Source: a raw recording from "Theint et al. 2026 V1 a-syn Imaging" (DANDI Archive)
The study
The authors inject primary visual cortex (V1) of Thy1-jRGECO1a mice with alpha-synuclein pre-formed fibrils, which seed aggregates, or a control solution, then image the awake mice through a cranial window over following months to ask how cortical alpha-synuclein pathology affects spontaneous and visually evoked activity.

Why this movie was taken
It is one of many sessions across mice, depths, months and conditions (gratings or black screen). Here awake head-fixed mouse 122 views gratings 8 months after injection; its treatment group is not given. Two-photon imaging, V1 upper layers, 200 µm deep. Left: jRGECO1a fluorescence (shown in grey), which brightens when neurons and their processes fire; it does not report aggregates. Right: dF/F of the same field against each pixel's 30th percentile, black 0% to white +60%; faint flickering grain is photon noise. By protocol, gratings in one of 8 directions last 1 s with 3 s of gray between; onsets and directions are not in the file. A 59.6 s excerpt, 150 frames, each averaging 4 raw frames (10 Hz), so 0.4 s apart; rigidly aligned, smoothed; depth motion remains. Pixels 1.1 µm.

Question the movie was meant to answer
What activity, if any, is seen in this V1 field during grating presentation, and where and when?

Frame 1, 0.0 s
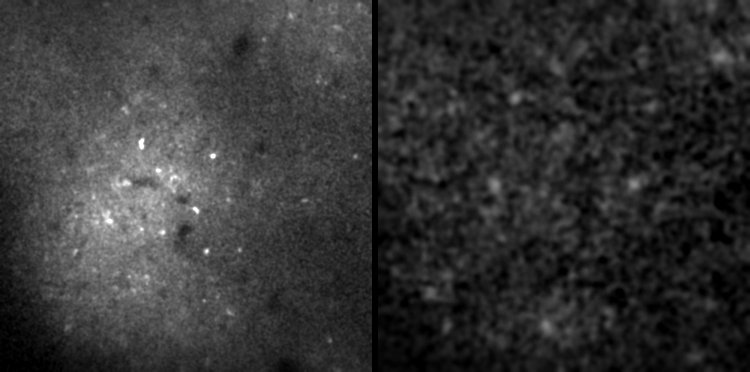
This is a patch of upper-layer visual cortex in an awake mouse, where pyramidal neurons sit in a dense mesh of dendrites and axons, the neuropil. Thalamic and local cortical inputs drive these cells, and in healthy mouse V1 many of them prefer particular grating directions, while inhibitory neurons and arousal set how strongly they respond. Spikes open voltage-gated calcium channels; calcium binding brightens jRGECO1a within tens to hundreds of milliseconds, and in Thy1-jRGECO1a lines the signal of layer 2/3 cells halves again within about 0.11 to 0.18 s of the last response peak (PMC6181368). Each 0.4 s frame therefore blurs together nearby spikes, but a signal can largely vanish from one frame to the next. The gratings test whether this network responds, and whether it does so in single cells or as a shared neuropil signal. Alpha-synuclein could alter either, but this mouse's treatment is unknown.

At the start the neuropil is mildly active rather than at rest: mean fluorescence lies about 9% above baseline across the field. Diffuse fluorescence comes mostly from neuropil, with few recognisable cell bodies, and the dark gaps are probably blood vessels or unlabelled somata. The compact bright spots do not stand out in dF/F, so their brightness is not evidence of firing; they are probably indicator stored in lysosomes, known for jRGECO1a (PMC4846379), or autofluorescent lipofuscin. A few faint, scattered dF/F spots rise above the grain, possibly weak local activity.

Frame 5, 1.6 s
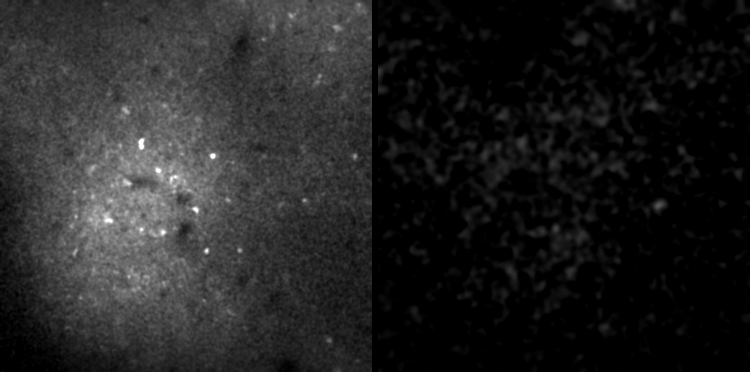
The shared neuropil signal rises and then falls back to baseline within one frame. Field-wide calcium dips at 0.4 s, recovers to about 12% above baseline at 0.8 to 1.2 s, mostly in the brighter half of the field, then drops almost everywhere by 1.6 s. A fall in shared synaptic drive or arousal could let calcium clear from many dendrites and axons together, and the indicator is fast enough to follow it in 0.4 s. A small depth shift could add to the drop, but the vessel shadows and compact bright spots keep their contrast, so motion alone is a poor explanation. It is a loss of a modest extra signal, not network silencing.

Against this, one small spot away from the bright cluster appears at 1.2 s and persists at 1.6 s while its surroundings darken, suggesting local calcium entry in a process or small cell body. Another near the centre is clear only at 0.4 s, so it is weaker evidence. With grating times unknown, neither can be called visually evoked.

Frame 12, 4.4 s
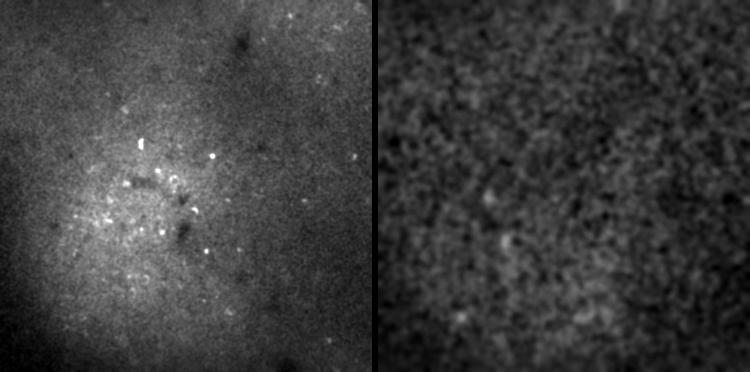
The neuropil moves from its lowest level so far into a field-wide rise. Shared signal bottoms out at 2.0 s, recovers slightly at 2.4 s, then stays low until it climbs almost everywhere within one frame at 4.4 s, to about 12% dF/F. So broad a step would fit many dendrites and axons receiving common input, from a grating or a change in arousal. The compact bright spots and vessel shadows hold steady through the step, so a depth shift is at most a small part of it.

Activity in single structures is sparse and brief. At 2.4 s calcium rises at or beside a ring-shaped, probably nucleus-excluding cell body in the bright cluster, by about a third, and is nearly gone by 3.2 s, as after a short spike burst. So the cluster is not entirely inert. Other small spots follow at 3.2 s and 4.4 s in different places, without shared timing. The spot noted at 1.6 s has gone by 2.0 s.

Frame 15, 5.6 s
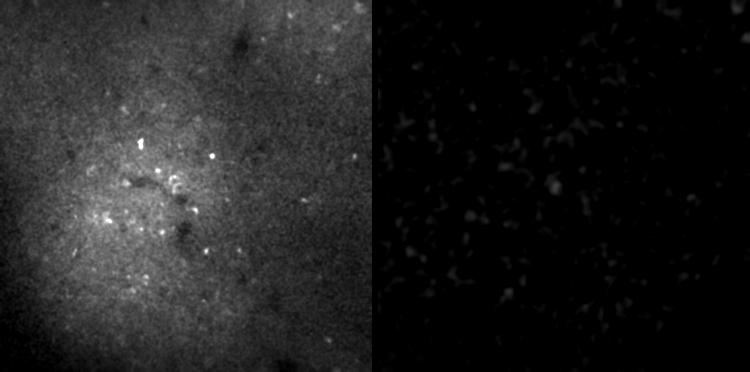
The neuropil holds and strengthens its shared rise for about 1.2 s, then loses it completely. The elevation seen at 4.4 s grows through 4.8 s to a plateau near 18% dF/F at 5.2 s, strongest in the brighter half of the field, so it was not a one-frame jump. That build fits many dendrites and axons receiving sustained common input. Its length would suit a 1 s grating, but an arousal change could look similar. The collapse to just below baseline by 5.6 s is abrupt but not too fast for calcium: in Thy1-jRGECO1a cortex the signal halves in under 0.2 s (PMC6181368). The bright reference spots keep their contrast through it, so common drive probably stops, with motion a minor contributor.

On top of the shared rise, a few small structures brighten: one beside the cluster at 4.8 s, weaker at 5.2 s, and others at 5.2 s below the cluster and at the field's outer edge. They are probably active processes or small somata. Only weak signal remains at 5.6 s, including at the ring-shaped cell.

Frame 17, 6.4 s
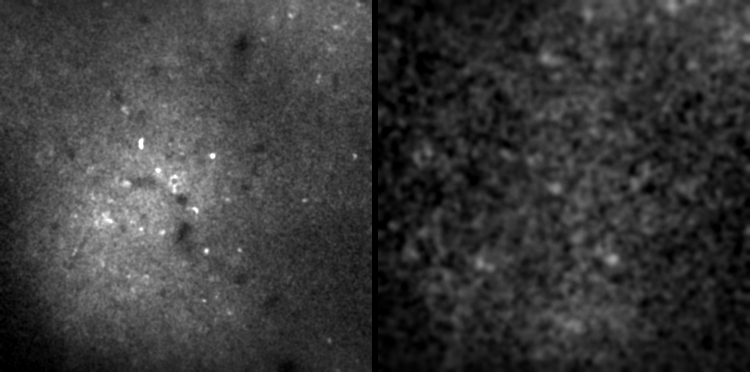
The neuropil falls further and then rises abruptly across the whole field. At 6.0 s almost every region sits below its baseline, the mean about 8% under; one frame later the elevation is broad, about 10% dF/F and uneven. Withdrawal of ongoing synaptic input, then synchronous input to many dendrites and axons, could move calcium this fast. The cluster's ring-shaped cell dims at 6.0 s and is brighter at 6.4 s, but neighbouring compact spots and vessel shadows do not blur, so this looks more like the cell's own calcium than tissue moving in depth and back.

This rise starts about 2 s after the one at 4.4 s. Gratings should begin every 4 s, so both cannot be grating-onset responses; a response to grating offset, arousal or spontaneous network activity must explain at least one.

A few small structures exceed the shared rise, including two below the cluster and one at the ring-shaped cell. One of those below is the structure already raised at 4.8 s, so it is being recruited again. A faint second ring, probably another soma, appears at the cluster's far side with weak dF/F. One frame cannot establish firing.

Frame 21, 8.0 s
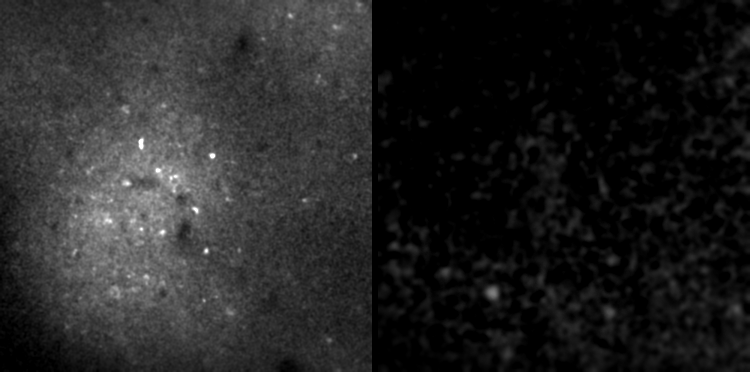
A small group of neighbouring cells or processes, mostly below the bright cluster, takes up calcium together at 6.8 s, as the shared neuropil rise peaks. This is the clearest local activity so far, and unlike the earlier scattered spots, these share timing. At least four exceed their surroundings by 20 to 50%. The best case is a ring-shaped, probably nucleus-excluding soma: it brightens sharply at 6.8 s, stays bright at 7.2 s, and is still raised at 8.0 s while its surroundings go dark. With an indicator that halves in under 0.2 s, more than a second of elevation means the cell probably keeps firing instead of clearing one burst. The brightest member halves by 7.2 s and then fades, as after a brief burst; the structure raised at 4.8 s joins again.

The neuropil declines from 7.2 s and is at baseline by 8.0 s, consistent with common input ending. Shared grating drive, a response to grating offset, arousal or a spontaneous local event could each have recruited the group.

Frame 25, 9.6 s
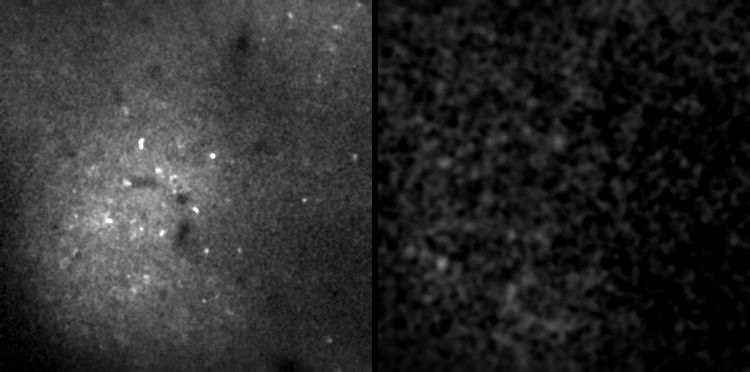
The neuropil goes through another shared calcium rise and fall, and this one strengthens the case for a visual contribution. Signal lifts across the field at 8.4 s, holds at 8.8 s, peaks at 9.2 s near 15% dF/F, and falls by 9.6 s, furthest in the dimmer half. Onset, peak and collapse each come 4 s after those of the 4.4 to 5.6 s episode, matching the grating cycle, and the rise at 0.8 to 1.2 s with its drop at 1.6 s fits too. Repeated thalamic and local drive could explain this; in mouse V1, neuropil follows gratings more reliably than neighbouring somata do (PMC5519560). The 6.4 s rise falls off this rhythm, so spontaneous activity, arousal or motion also matters.

The soma active at 6.8 s fades into the background around 8.4 s. The structure beside the cluster that was raised at 4.8 s is weakly raised again at 8.8 s, also one cycle later; others last one frame. Shared neuropil signal, not coordinated somatic firing, dominates.

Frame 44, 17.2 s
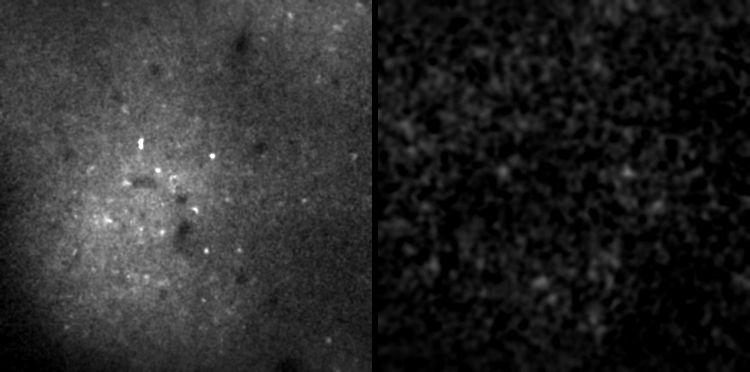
The neuropil sinks to baseline after 10.0 s and then rises on the cycle seen before: shared calcium climbs within one frame at 12.8 s, peaks at 13.2 s near 12% dF/F, exactly 4 s after the 9.2 s peak, and has mostly gone by 13.6 s. This is the fourth such episode, after 0.8 to 1.2, 5.2 and 9.2 s, so a grating-driven response becomes the best explanation for that part of the signal. A slower, weaker elevation from 14.8 to 15.6 s lies outside the rhythm and needs spontaneous drive or arousal; a smaller high at 16.8 s, falling by 17.2 s, is back on time.

Local activity is separate. A soma or process just above the cluster's ring-shaped cell is raised at 10.0 and 10.4 s, in the trough, so it fires without shared drive. One below the cluster joins the rise at 12.8 to 13.2 s. The clearest group comes at 15.2 to 16.0 s, when several somata or processes along the outer lower edge of the bright half and one beyond the cluster in the dim half brighten, each for two or three frames. A pair at 16.8 s partly persists at 17.2 s. No field-wide somatic response is seen.

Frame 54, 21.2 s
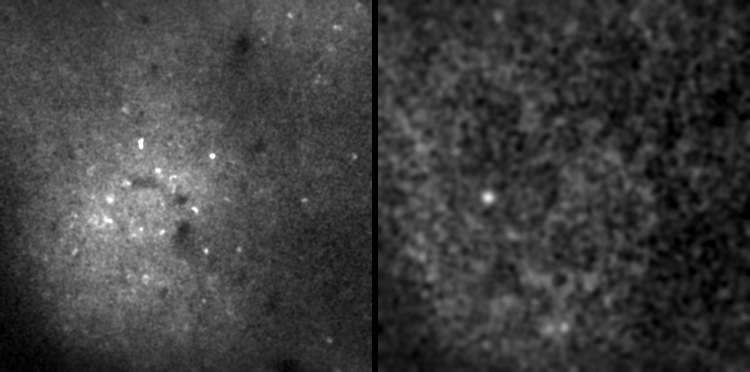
The neuropil makes two more shared rises, at 19.2 and 21.2 s, each following a near-total fall, at 18.0 and 20.0 s. The 21.2 s rise builds from 20.4 s to about 13% dF/F, is strongest in the brighter half and falls where the 4 s rhythm puts a peak; the 19.2 s rise, like that at 6.4 s, does not. Gratings can therefore account for one rise, while arousal or spontaneous drive must add the other.

The ring-shaped soma that fired at 6.8 s is raised again at 17.6 to 18.0 s while the neuropil is at its lowest, so this cell is active without shared drive. A structure in the dim half recurs at 18.8 s, having been raised at 16.8 to 17.2 s.

A strong compact signal appears at 21.2 s, about 37% above its surroundings, where a small soma or process beside the cluster brightens sharply, having been inconspicuous at 20.4 s. Nearby bright spots stay sharp, favouring calcium entry from a spike burst. A weaker pair below the cluster may be active too; most other cells are not.

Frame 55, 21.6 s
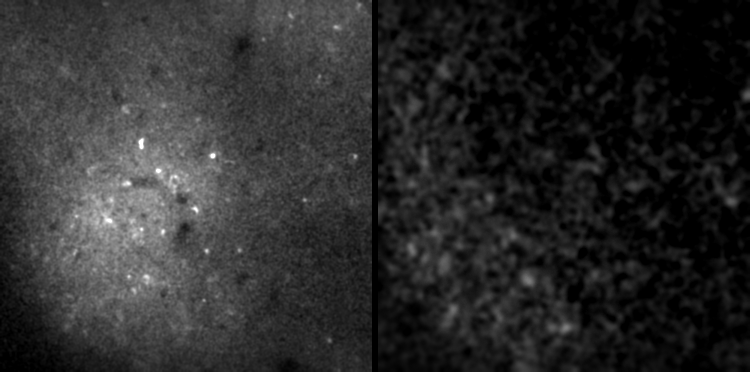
The neuropil loses most of its shared calcium signal within one frame, as at 5.6, 9.6 and 13.6 s, at the same point of the 4 s cycle. The compact signal beside the cluster falls with it, from 37% to about 11% above its surroundings in 0.4 s. That is what a brief spike burst should look like here, since Thy1-jRGECO1a signal halves in under 0.2 s (PMC6181368) and a faint tail does remain. The compact bright spots hold their contrast in the same frame, so the structure probably stopped firing; its being carried out of focus is possible but not needed.

Weak signal survives mainly in the brighter half, around and below the cluster, including the earlier pair. This could be calcium still clearing or weak continued firing in local processes. No new somatic response is convincing.

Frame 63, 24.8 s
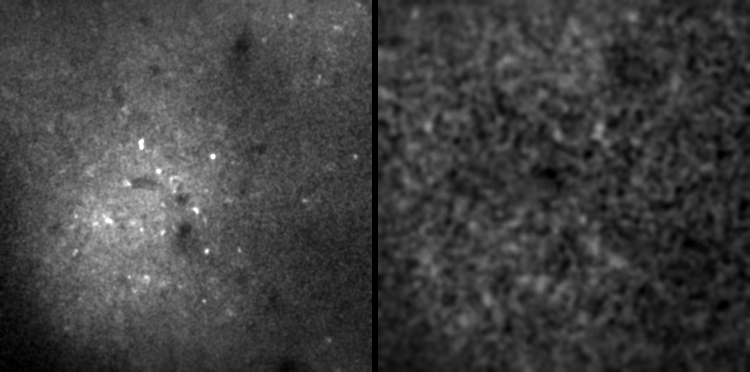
The neuropil sinks to a field-wide trough and then builds a shared rise over about 2 s. Signal is below baseline by 22.8 s, returns from 23.2 s, dips slightly at 24.0 s, and by 24.8 s is raised nearly evenly to about 14% dF/F, including the dimmer half. The final climb from 24.4 to 24.8 s and the high point suit the 4 s rhythm; the earlier part, at 23.2 to 23.6 s, comes too soon, so slowly rising arousal or spontaneous drive probably adds to a grating response.

Three compact structures, probably small somata or processes, brighten together at 23.6 s, one within the cluster and two below it, each 30 to 40% above its surroundings. One below, already weakly raised at 23.2 s, is gone by 24.0 s. The other two stay bright at 24.0 s, one of them slightly brighter still, and fade at 24.4 s. Nearly a second of signal outlasts indicator clearance, so these two probably fire repeatedly, driven by shared input that arrives before the neuropil peak. They fade as the neuropil stays raised, so somatic activity again remains sparse and brief.

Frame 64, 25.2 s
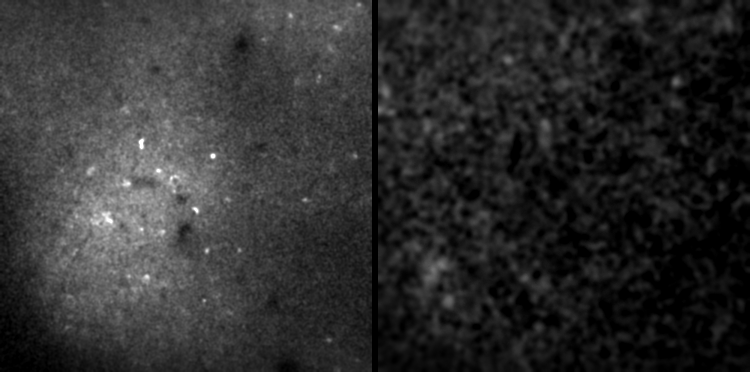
The neuropil loses most of its shared calcium signal within one frame, ending the build that peaked at 24.8 s. The mean falls from about 14% to 6%, almost everywhere and deepest in the dimmer half; weak signal survives in the brighter half. Withdrawal of common drive fits, since the indicator can clear in this time.

The collapse comes one frame earlier than after the 5.2, 9.2 and 21.2 s peaks. A single 0.4 s frame is a small deviation, within what varying response duration or arousal could produce, so the 24.8 s rise still fits the grating cycle.

Two neighbouring patches at the outer side of the bright half, below the cluster, now stand out. One was already weakly raised at 24.8 s, so they are probably local processes or small somata still taking up calcium as shared drive ends; one coincides with the site that was brightest at 15.6 s. No field-wide somatic response is seen.

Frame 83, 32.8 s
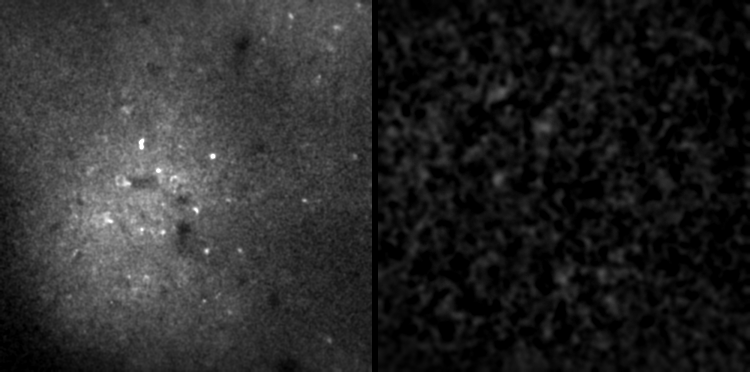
Two somata of the cluster fire strongly while the neuropil stays mostly low. At 27.2 s a soma just above the ring-shaped cell, at the site raised at 10.0 s, brightens by about half while the field around it is dark, and most of the signal is gone one frame later. At 29.6 s the ring-shaped cell itself lights up as a complete ring around its nucleus, about a third above baseline, and fades by 30.0 s. Neighbouring bright spots do not change, so these are spike bursts, the first clearly independent of shared drive.

The neuropil is at or below baseline at 25.6 s and 27.2 to 28.0 s, rises modestly at 29.6 and again at 31.2 to 31.6 s, then falls below baseline at 32.0 to 32.4 s. At 28.8 to 29.2 s, when the 4 s rhythm predicts a peak, signal is near baseline: this is the first cycle to fail. Spontaneous drive or arousal fits the two rises better.

Several small structures brighten with the 31.2 to 31.6 s rise. The strongest at 31.6 s, below the cluster, lies at one of the 25.2 s patches and persists at 32.0 s after the neuropil collapses, suggesting a repeatedly recruited cell. At 32.8 s it is gone, while a soma beside the cluster's dark gap becomes weakly raised.

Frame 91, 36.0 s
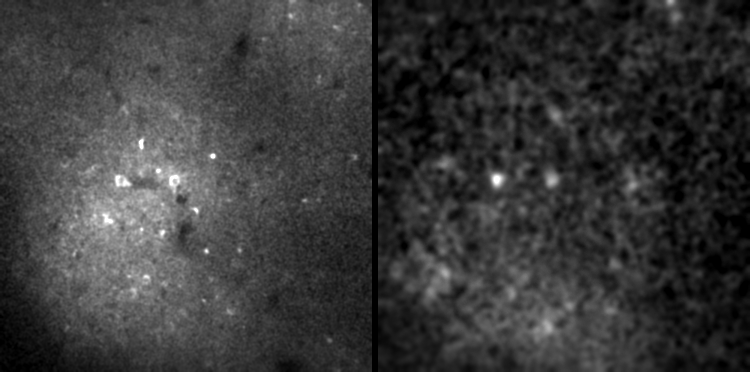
Two somata flanking the cluster's dark gap brighten together at 36.0 s as shared neuropil calcium rises, mainly in the brighter half below them. The stronger is the soma noted at 32.8 s, which is lost in the 34.0 s trough, weakly raised at 35.2 to 35.6 s and now about 50% above baseline; the other is the cluster's ring-shaped cell. Both show bright rims around a dark nucleus in raw fluorescence, as active cells should, and most compact bright spots nearby are unchanged. Shared input driving spike bursts explains this best; the decay is still unseen.

Before this, the neuropil shows only a small high at 33.2 s, where the 4 s rhythm predicts a peak, falls almost to nothing at 34.0 s, recovers to about 7% by 35.2 s, first in the dimmer half, and fades by 35.6 s. The later recovery falls off the rhythm and the 36.0 s rise begins slightly early, so spontaneous drive or arousal contributes.

A small structure above the cluster stays raised from 33.2 to 34.4 s, through the trough, as it briefly was at 31.2 s, favouring local calcium entry over shared drive. Another, in the dimmer half, brightens at 34.4 to 34.8 s and is gone by 35.6 s. Local activity remains sparse and staggered.

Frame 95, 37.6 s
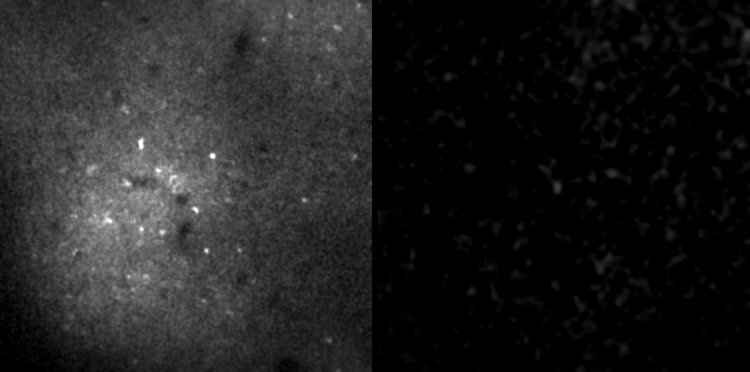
The neuropil holds its shared calcium rise from 36.4 to 36.8 s near 12 to 14% dF/F, spreading beyond the brighter half, then declines by 37.2 s and drops below baseline almost everywhere at 37.6 s. Common drive ending explains this, since the indicator clears fast enough. The plateau covers the 4 s rhythm's predicted peak and the collapse falls on it, so a grating response probably contributes, on top of drive that began early.

The two somata flanking the dark gap now show their decay: the stronger one halves at 36.4 s, the cluster's ring-shaped cell stays raised, and both are lost by 36.8 s. That is the course of brief spike bursts.

Two small structures below the cluster brighten at 36.8 s and persist at 37.2 s as the neuropil falls, favouring local calcium entry. They are the same structures raised at 4.8 to 5.2 s, 32 s earlier. Eight grating directions at 4 s each take 32 s, so if directions repeat in a fixed order these cells may be answering the same grating; two occasions only suggest it.

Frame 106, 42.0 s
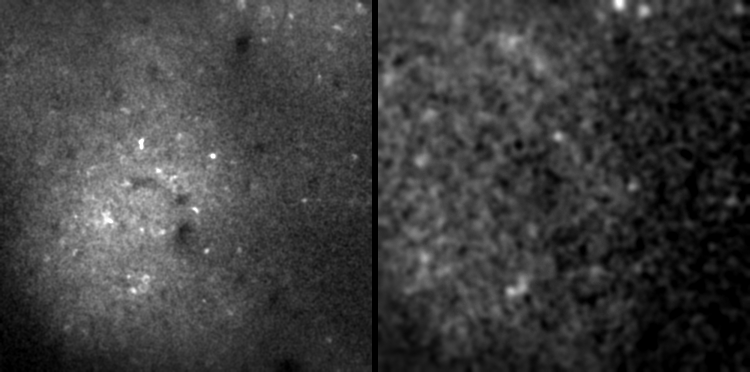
A group of cells below and beside the bright cluster fires together at 38.8 s, during a small shared neuropil rise. It includes the ring-shaped soma and three other sites active at 6.8 s, exactly 32 s earlier, and repeats that pattern more closely than any other two separate moments so far. The soma is brightest at 39.2 s, after the neuropil has fallen, and still raised at 40.0 s, again longer than indicator clearance, so it probably keeps firing. A full set of eight gratings takes 32 s, so the repeat would suit a direction-selective response if the order is fixed; it comes about 2 s after the neuropil's usual peak, so it may follow grating offset.

The neuropil otherwise stays low and variable, then rises strongly at 42.0 s. Small rises at 38.4 to 38.8 and 40.4 s reach into the dimmer half, separated by a near-total trough. At 40.8 to 41.2 s, where the 4 s rhythm predicts a peak, signal is low: a second failed cycle. The 42.0 s rise fills the brighter half at about twice the strength of the dimmer half and comes where the rhythm predicts a trough, so arousal or spontaneous drive fits better. A different structure below the cluster brightens with it; its decay is unseen.

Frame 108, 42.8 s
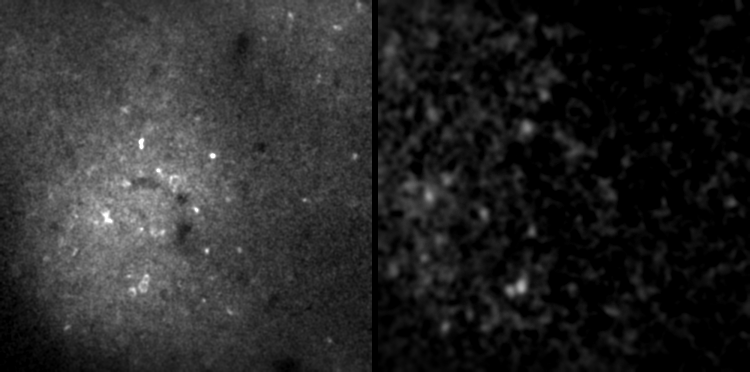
The neuropil holds its shared calcium rise through 42.4 s, still about twice as strong in the brighter half, then loses most of it by 42.8 s, keeping weak signal mainly in the brighter half. The plateau comes where the 4 s rhythm predicts a trough, so arousal or spontaneous drive still fits better than a grating. The fall is within what the indicator can follow, so shared drive ending is enough to explain it.

Several small structures outlast the shared rise. A process above the cluster appears as a spot at 42.0 s, brightens into a short streak at 42.4 s and leaves a faint trace at 42.8 s, as if calcium rose along a stretch of dendrite or axon. A neighbouring spot appears at 42.4 s and also persists, while another lasts one frame.

The structure below the cluster, whose decay was unseen, stays raised and resolves into two adjacent spots, one fading as the other peaks at 42.8 s. Neighbouring bright spots do not change in step, so this is probably sustained, slightly staggered firing in small neighbouring somata; refocusing remains possible.

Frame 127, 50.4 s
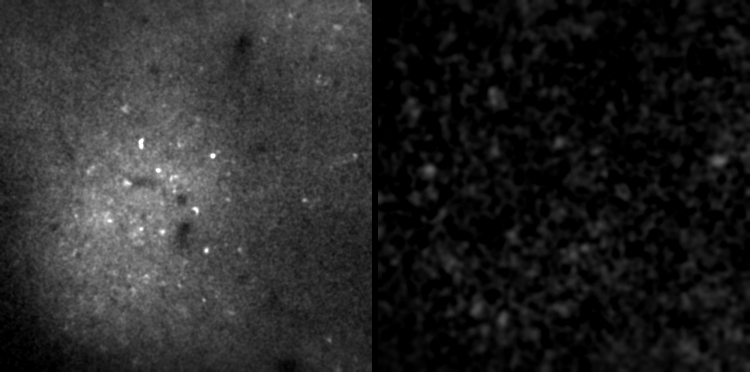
A probable soma above the cluster gives one of the strongest compact signals yet, within a shared neuropil rise. It is raised by about 40% at 44.8 s, peaks near 58% at 45.2 s and declines through 45.6 s to a faint remnant at 46.4 s, while the neuropil collapses around it. Its brightening in raw fluorescence is what firing should produce, and the slow decline over more than a second points to continued spiking. Several smaller structures in the brighter half are raised with it, one already at 44.0 s, perhaps recruited by the shared drive.

The neuropil keeps a moderate elevation, mainly in the brighter half, from 43.2 s, reaches a peak of about 8% at 45.2 s and is below baseline by 45.6 to 46.8 s. Peak and collapse both fit the 4 s rhythm, so a grating response probably contributes. At 48.8 to 49.2 s, when the next peak is due, signal is at or below baseline, with only weak elevations at 48.0 and 50.4 s: responses fail or are too small to see in some cycles. The two spots below the cluster are lost by 44.0 s. By 50.4 s only weak, scattered spots remain.

